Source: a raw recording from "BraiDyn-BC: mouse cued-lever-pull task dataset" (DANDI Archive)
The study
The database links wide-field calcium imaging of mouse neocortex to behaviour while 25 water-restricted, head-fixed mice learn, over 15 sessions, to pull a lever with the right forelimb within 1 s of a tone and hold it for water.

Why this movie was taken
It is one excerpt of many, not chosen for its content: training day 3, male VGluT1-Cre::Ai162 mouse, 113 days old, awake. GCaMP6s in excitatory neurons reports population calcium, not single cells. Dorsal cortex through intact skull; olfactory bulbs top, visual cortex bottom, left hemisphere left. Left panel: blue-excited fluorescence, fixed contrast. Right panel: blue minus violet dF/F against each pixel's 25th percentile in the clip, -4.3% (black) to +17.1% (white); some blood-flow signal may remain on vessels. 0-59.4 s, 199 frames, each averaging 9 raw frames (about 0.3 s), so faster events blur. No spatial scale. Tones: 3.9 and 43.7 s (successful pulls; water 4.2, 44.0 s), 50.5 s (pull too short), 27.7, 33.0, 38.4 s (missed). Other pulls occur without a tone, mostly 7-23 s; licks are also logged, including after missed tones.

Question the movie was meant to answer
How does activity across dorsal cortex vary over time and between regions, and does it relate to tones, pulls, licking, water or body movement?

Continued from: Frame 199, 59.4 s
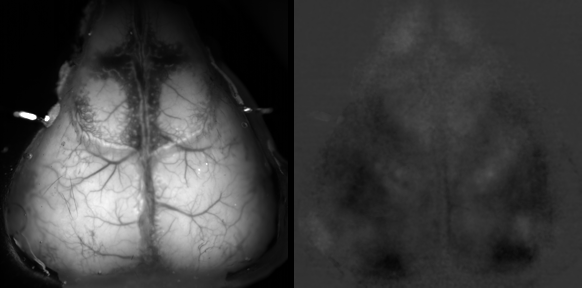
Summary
Dorsal cortex in this awake mouse moved repeatedly among a few widespread, mostly bilateral states. Long-range connections link these areas, and GCaMP6s reports their pooled excitatory activity with slow decay. In one state, visual and often frontolateral cortex were active while the central patches, probably limb and trunk somatosensory cortex, sat at baseline (21.6 s) or fell into paired troughs (3.3, 55.2, 57.9 s); at 42.9 s the active areas were mainly posterior-medial. In another, frontal motor, somatosensory and central areas rose together. This happened with all nine logged licking bouts: after all six tones, whether rewarded (4.2-6.6, 44.1-46.2 s), missed (28.8, 34.2, 39.3 s) or too short (51.9 s), and in three untoned bouts with pulls (10-11, 16.5, 23.7-24.6 s). Most strong waves ended with frontal cortex fading first and the centre lasting longest, possibly on continuing body feedback. Visual cortex varied partly independently, remaining high at 36.0 s but low at 45.9 s. By 59.4 s most cortex was near or below baseline.

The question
The movie answers partly. Activity varies within about a second and differs between regions: 23.7, 36.0 and 45.9 s have distinct patterns. It relates most clearly to movement. In 2 s averages, central and lateral somatosensory activity follow the load sensor (r about 0.6), frontal cortex less (0.46) and visual cortex not at all (-0.1). The centre shows a similar relation in three other mice, one of them at rest without tones or licks. Each tone is followed by broad activation, but licking starts 0.2-0.3 s after every tone, including the misses, so tone and licking cannot be separated at 0.3 s resolution. Frontal cortex was near baseline before the 38.4 s tone, whereas before 33.0 s, and in visual cortex before 27.7 s, changes had begun. A pull is not required, since none is logged after the misses, and water is not required either. Untoned bouts look similar, so movement is probably enough. The midline vessel signal rises with licking and pulling and with the load sensor (r about 0.8), so it marks movement rather than spiking. These correlations do not prove cause.

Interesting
First, visual with frontolateral or retrosplenial areas can be strongly active while central somatosensory cortex is low (21.6, 42.9, 55.2, 57.9 s). All four fall in intervals of low body load (0.4-0.6 of average) with no logged pull or lick. This could mark stillness combined with an arousal or eye-movement shift; whisking is not excluded. The pattern is well supported; its cause is uncertain. Pupil, whisker and body video, then optogenetic or pharmacological changes in arousal, could test it.

Second, the olfactory bulbs often rise as cortical waves peak or fade (29.4, 35.4, 45.9 s), mostly peaking about 2-3 s after licking starts, but also after a brief pull without licking (56.1 s). Sniffing could explain this, with low to moderate confidence, because blood flow or motion may contribute. Respiration recording, nostril occlusion and a calcium-insensitive fluorophore control would help.

Third, central dominance switches sides without following the right-forelimb lever: right at 23.7-24.6 and 51.9 s, with pulls; left at 28.8-30.6 s, without one, and at 45.9-46.2 s, with one. Different limbs or postures may contribute. The asymmetry is visible, although clipping limits comparison; its cause is a guess. Tracking all limbs across many bouts, mapping limb areas by touch and blocking forelimb feedback would test it.

